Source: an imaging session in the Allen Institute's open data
# Some familiar pictures silence VIP cells, and others slowly let them go

VIP interneurons in visual cortex are best known for following the animal's running and arousal. The thirteen recorded here, in the upper layers of one mouse's primary visual cortex, mostly followed something else: which of eight familiar photographs was being flashed, and how long it had been repeating. Three pictures held the cells silent. Three others let them climb back, over five to eight seconds, towards the activity they showed in front of a blank screen. The first flash of a silencing picture then shut them down again.

The mouse was trained to report picture changes, but on this day it ignored them, earning two rewards from 334 changes. It was far from asleep, running for 60% of the hour and covering about 670 metres. The session therefore shows what this circuit does with well-learned pictures in an alert animal that is not acting on them.

## The circuit and the experiment

VIP cells, named for the vasoactive intestinal peptide they make, are inhibitory neurons whose main targets are other inhibitory neurons, especially somatostatin cells. Somatostatin cells inhibit the excitatory pyramidal cells, so VIP activity tends to release pyramidal cells from inhibition. Somatostatin cells also inhibit VIP cells in return. Other work shows that the two prefer opposite conditions: strong, high-contrast patterns drive somatostatin cells and suppress VIP cells, while faint patterns favour VIP cells (Millman et al., 2020, eLife). Only VIP cells were recorded here, so every statement below about their partners is inference.

The cells lay 175 micrometres deep in a five-month-old male and were imaged 31 times a second with the calcium indicator GCaMP6f. A picture appeared for a quarter of a second, followed by half a second of grey. It repeated in a series, typically twelve flashes or nine seconds long, and then another picture took over. A lick just after the change earned water. About 3% of flashes were left out. The mouse had seen these pictures in 17 earlier sessions. Five minutes of plain grey came before and after the hour of flashes, and a short repeated film ended the session.

Activity is given as the percentage rise in fluorescence over a cell's quiet level (ΔF/F), averaged over the thirteen cells unless stated otherwise. Noise alone gives about 2% on this scale, so 2% means no detectable activity. A trace of screen light reaching the microscope confirmed that picture times and cell signals agree to within one imaging frame.

## 1. The cells were most active with nothing to see

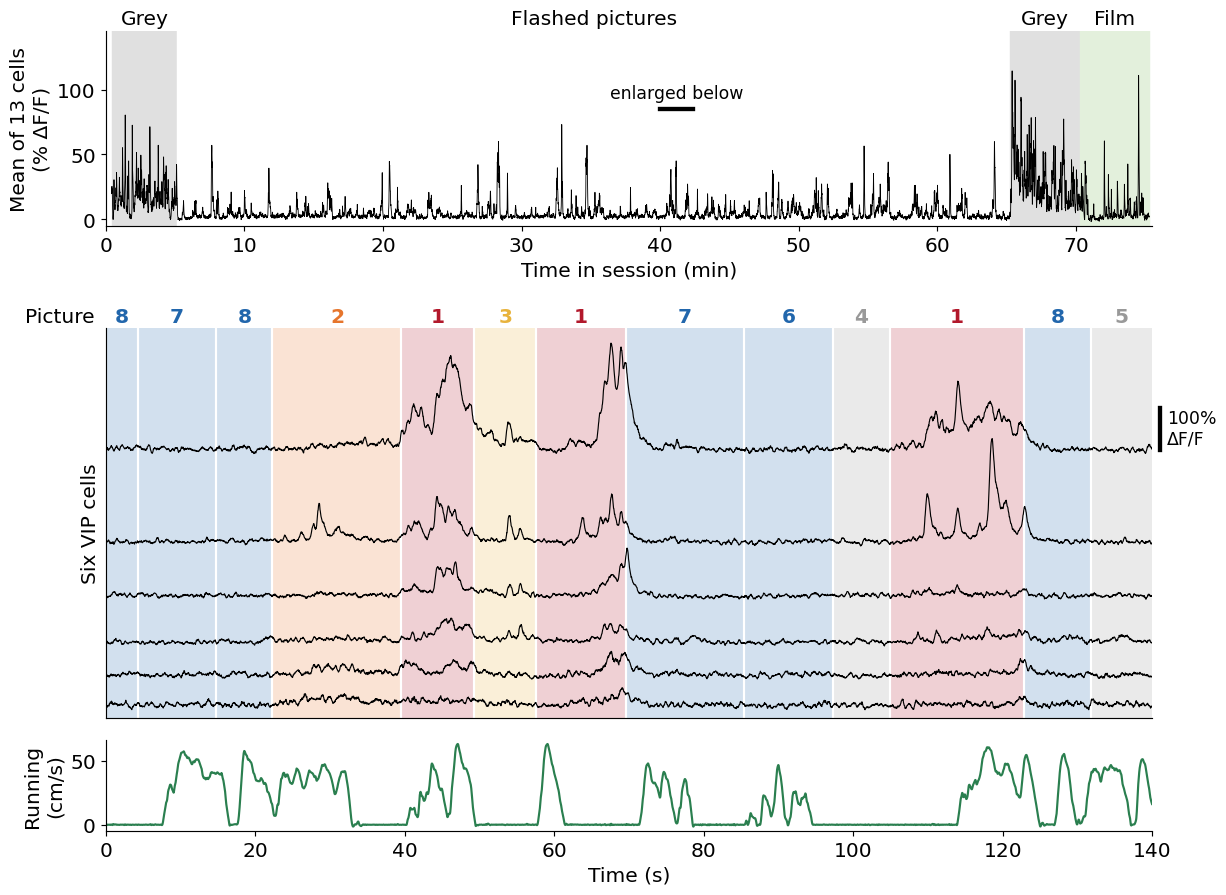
The top trace shows the whole session. The population averaged 18% during the first grey period, 5% during the hour of flashes and 29% during the second grey period. All thirteen cells were more active in each grey period than during the flashes, and their inferred firing was about seven to ten times higher. The film also held them low, at 7%. Fading of the indicator cannot explain this, because activity came back. Nor can running, which took up 60% of the flash period and 58% of the grey period that followed.

The screen was grey for two-thirds of the time even during the flashes. A quarter-second picture therefore restrained these cells well beyond its own duration. This fits the known suppression of VIP cells by contrast. Familiarity probably matters too, since in this task familiar pictures are known to suppress VIP cells while new ones excite them (Garrett et al., 2020, eLife). The grey screen sets the reference for what follows: left alone, these cells were active, and the pictures differed in how much of that activity they removed.

The enlarged stretch, chosen as a clear example, shows six cells with the current picture marked in colour. The cells lie flat through whole bouts of fast running, then burst together when certain pictures come round.

## 2. The cells largely agreed on which pictures silenced them

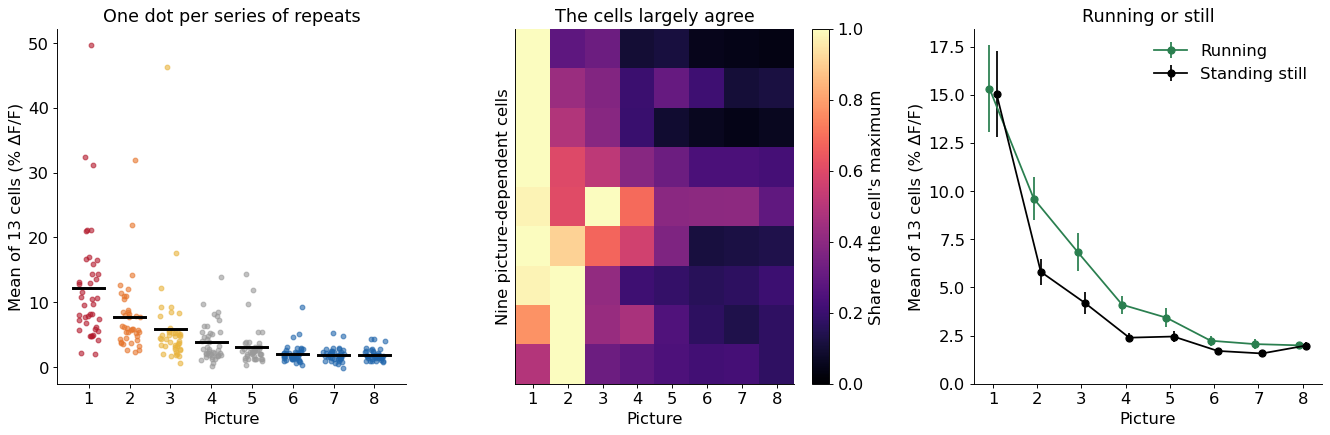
The pictures are numbered here by how much activity they allowed. Between the sixth and tenth flashes of a series, the population averaged 12.2% under picture 1, 7.7% under picture 2 and 5.9% under picture 3. These are the permissive pictures. Pictures 4 and 5 allowed 3.8% and 3.1%. Pictures 6 to 8, the silencing pictures, allowed 1.9 to 2.1%, which is the noise floor. Each picture had about forty series, and the pattern in the first half-hour predicted that in the second (correlation 0.93).

Nine of the thirteen cells depended on the picture far more than shuffled picture labels would give. The other four were nearly silent throughout the flashes. Among the nine, five favoured picture 1, three picture 2 and one picture 3, and the typical pair had profiles that correlated at 0.81. The population produced 65 large bursts during the hour, moments when its average passed 20%. Of these, 36 began under picture 1 alone and only two under the three silencing pictures together.

The agreement was not total. One cell was more than three times as active under picture 1 as under picture 2, while another leaned the opposite way. The pattern across cells told these two pictures apart in 83% of held-out series. The three silencing pictures could not be told from one another.

Running speed, pupil size and brain movement did not differ reliably between pictures. The effect was about ten times larger in the cells than in the tissue around them, and it was present in the grey gaps between flashes, so stray screen light does not explain it.

Even picture 1 left every cell below its average over the two grey periods, although after ten flashes the population reached about 17%, close to the first of them. The simplest reading is that the apparent preference is weak suppression, though picture 1 may also excite some cells. A pool of somatostatin cells, driven hard by some pictures and weakly by others, would impose one ranking on all the VIP cells it reaches. A plausible guess is that the permissive pictures have little contrast in the part of the scene this patch of cortex sees. The pictures themselves were not available to check this, and another patch might rank them differently.

## 3. Activity grew with repetition, over seconds

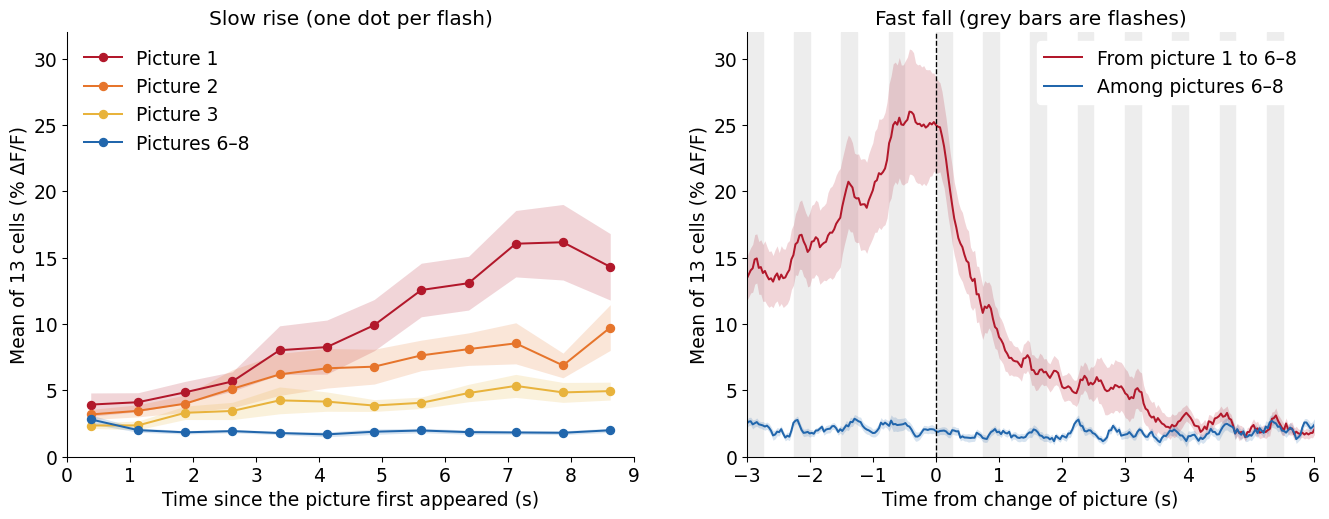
Most visual neurons respond best to the first showing of a picture and less to its repeats. These cells did the reverse. The left panel follows series that began after one of the five less permissive pictures. Under picture 1, activity rose from 4.5% on the second and third flashes to 14.2% on the ninth and tenth, and it rose in 26 of 28 series. It reached half its late level after about 4.4 seconds (95% interval 2.9 to 5.4). Pictures 2, 3 and 4 produced smaller but reliable climbs, and all nine picture-dependent cells took part. Under the silencing pictures nothing grew.

The smooth average hides a rougher process. In a single series the cells often stayed low for several flashes and then burst, typically for about a second and once for twelve. The median large burst began on the tenth flash. Repetition raised the chance of an outbreak as well as the background level.

Calcium signals are sluggish, but not this sluggish. The fluorescence fell with a time constant of about 0.9 seconds, so steady firing would have levelled off within about three. Inferred firing, which discounts that lag, rose roughly eightfold between early and late flashes of picture 1. Running and pupil size showed no matching climb.

A likely mechanism is that the suppression adapts. During ten seconds of continuous high-contrast stimulation, VIP cells in this area are known to grow more active while most somatostatin cells weaken (Heintz et al., 2022, Nature Communications). If inhibition from a weak picture fades a little with each flash, VIP cells will eventually escape, and by inhibiting their inhibitors they could turn the escape into a burst. Slowly strengthening excitation would look the same, however. Somatostatin cells in a deeper layer have also been found to gain activity during familiar gratings (Hayden et al., 2021, Journal of Neuroscience), so their weakening here cannot be taken for granted.

## 4. One flash cut the activity off, but only with the right picture

The right panel shows the 18 occasions when picture 1 gave way to a silencing picture. The population stood at 25% just before the change, and half of that activity was gone 0.55 seconds later. Many of these changes happened to land on bursts, hence the rise beforehand; other series of picture 1 ended near 15%. But the fall was not just bursts running their course, because equally high activity held steady when picture 1 simply repeated.

Inferred firing fell by 90% within the first flash and its following gap. The circuit took about eight times longer to rise halfway than to fall halfway, and the indicator probably hides how fast the fall really was. Activity dropped at 50 of the 53 changes from any permissive picture to a silencing one. The new picture always went on repeating, so whether one flash alone would erase the slow build-up is unknown.

Change itself did not excite the cells. At 125 changes that found them silent, the new picture added 0.2 percentage points in its first 0.6 seconds, and no cell responded reliably. Nor did every change reset them. Switching between pictures 2 and 3 caused a small dip, from 6.9% to 5.5%, and switching from either to picture 1 caused none.

The previous picture also left a trace. Between 3 and 4.5 seconds into a permissive series, activity was about 10% if the preceding picture had also been permissive and 6% if it had been silencing. Leftover fluorescence explains about one point of that gap, judging by the same comparison under silencing pictures. The trace came mainly from series of pictures 2 and 3. Between 4.5 and 7.5 seconds it was no longer clearly beyond chance (10.7% against 8.3%), and picture 1 reached the same level whichever kind had preceded it.

The circuit thus seems to carry its state across a change of picture for a few seconds. That argues against a pure count of identical repeats, and against a pure signal of surprise. It suggests a suppression that builds quickly, wears off slowly and is partly shared between pictures. Some of the slow climb may then be recovery from the previous picture, and some adaptation to the present one.

## 5. A missing flash released the cells a little, and longer gaps released them more

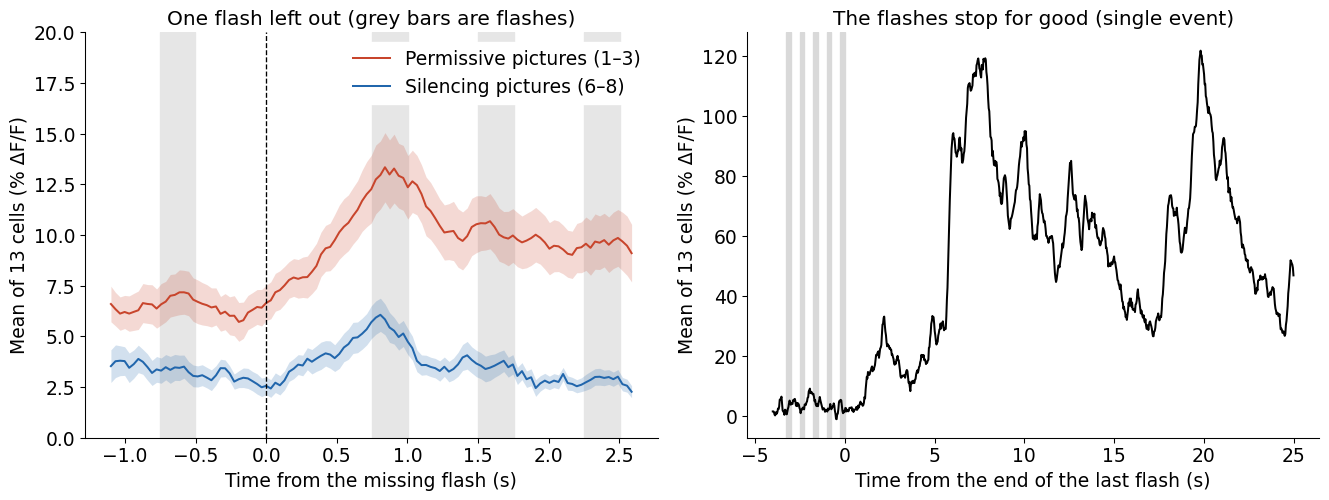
VIP cells are known to ramp up when a familiar flash is left out (Garrett et al., 2020, eLife), and they did so here without the mouse performing the task. Across 141 isolated omissions, activity rose 3.7 percentage points more than after comparable ordinary flashes, and eight cells showed this reliably. The excess appeared about 0.2 seconds after the flash was due and grew until the next picture arrived. It was uneven, with a tenth of the omissions supplying nearly half of the total.

The ramp was about the same size late in a series as early (3.7 against 3.6 points), although the picture had by then been confirmed many more times. It averaged 4.8 points under permissive pictures and 2.7 under silencing ones. That is the direction expected if stronger suppression takes longer to wear off, but the difference rests on a few large responses and is uncertain. The firmer result is that the ramp survived under the silencing pictures: one missing flash was enough to loosen even their hold.

Longer gaps gave more. When two flashes in a row were missing, activity went on rising through the second gap in eight of nine cases. When the flashes ended for good, the population first reached about 30%, then surged some six seconds after the last picture to a peak near 120%. Movement may have helped in this single instance: the surge followed a small turn of the wheel, and an equal one at twenty seconds came with a bout of running. The first minute of this grey period averaged 46% and the fifth 17%, which looks like a rebound from an hour of suppression.

The omission ramp is sometimes read as a signal that a prediction has failed. Here it looks at least as much like the first second of recovery towards the blank-screen state. Electrical recordings in the same task likewise found that visual cortical firing ramps straight through the time of the missing picture (Nitzan and Buzsáki, 2025, Science Advances). With only one flash rhythm, this session cannot rule out a learned expectation of timing.

## 6. Running mattered far less than the picture

Running usually excites VIP cells in this area (Pakan et al., 2016, eLife). Over the hour of flashes, however, this population averaged 5.3% during running and 4.9% at rest, a difference within chance. The current picture, its number of repeats and the picture before it together predicted 35% of the flash-to-flash variance in held-out stretches of the session. Running and pupil size together predicted under 1%.

Running did have effects, but they depended on the cell and on the screen. Three cells were consistently more active during running, and one was less active. Once a series was well under way, running raised the population from 5.8% to 9.6% under picture 2 and from 4.2% to 6.8% under picture 3, with smaller gains under pictures 4 and 5 (second figure, right panel). It added almost nothing under the silencing pictures. The two most sensitive cells each gained about ten points from running under permissive pictures, but three or fewer under silencing ones.

Under picture 1 the population reached 15% either way, but the average hid opposite effects. Those two cells still gained seven or eight points, while others lost about as much. On the grey screen, running raised the average from 12% to 20% before the task but left it unchanged afterwards.

A reasonable interpretation is that running gives a subset of these cells a push that strong suppression largely overrides. This mouse may also understate the effect. Its pauses were brief, with a median of 3.5 seconds, so it may seldom have reached true rest.

## 7. The cells rose together, with no clear leader

On the grey screen, with no stimulus to coordinate them, the typical pair of cells correlated at 0.34, against about zero when their records were shifted in time. Allowing for running, pupil size and brain movement left this unchanged. During the flashes, each cell's fluctuations lined up with those of the rest to within 0.1 seconds, so no sequence or travelling wave was resolved.

Neighbours may be more tightly linked. Apart from their average responses to the pictures, pairs closer than 100 micrometres correlated at 0.28, and pairs more than 200 micrometres apart at 0.10. But several of the quietest cells lay at the edge of the field. The trend was no longer reliable once each cell's overall tendency to correlate was allowed for, and it was weak on the grey screen.

Shared release from the same inhibitory cells would produce this joint activity, as would a shared excitatory input. Some VIP cells also release acetylcholine onto one another (Granger et al., 2020, eLife), which could help a burst spread. The recording cannot choose between these.

## What this suggests about the circuit

In this patch of cortex, VIP cells behaved like a slow, shared gauge of how little the recent visual input had suppressed them. They were high on a blank screen, rose under some repeated pictures and stayed at the floor under others. Averaged over all eight pictures they would have looked like weakly active cells with a small omission response, and most of their structure would have been missed.

If they disinhibit pyramidal cells as they do in other experiments, the effect would be to raise local sensitivity gradually when the input is weak and unchanging, and to drop it at once when a strong input arrives. That function is a guess. The evidence is thirteen cells in one disengaged mouse. Four bright ones, one of them probably a stretch of dendrite, supplied about 70% of the picture effect. The ranking held among the nine dim cells alone, except that pictures 1 and 2 were level. Whether the same slow release occurs when the mouse is working for its water, or when the pictures are new, this session cannot say.

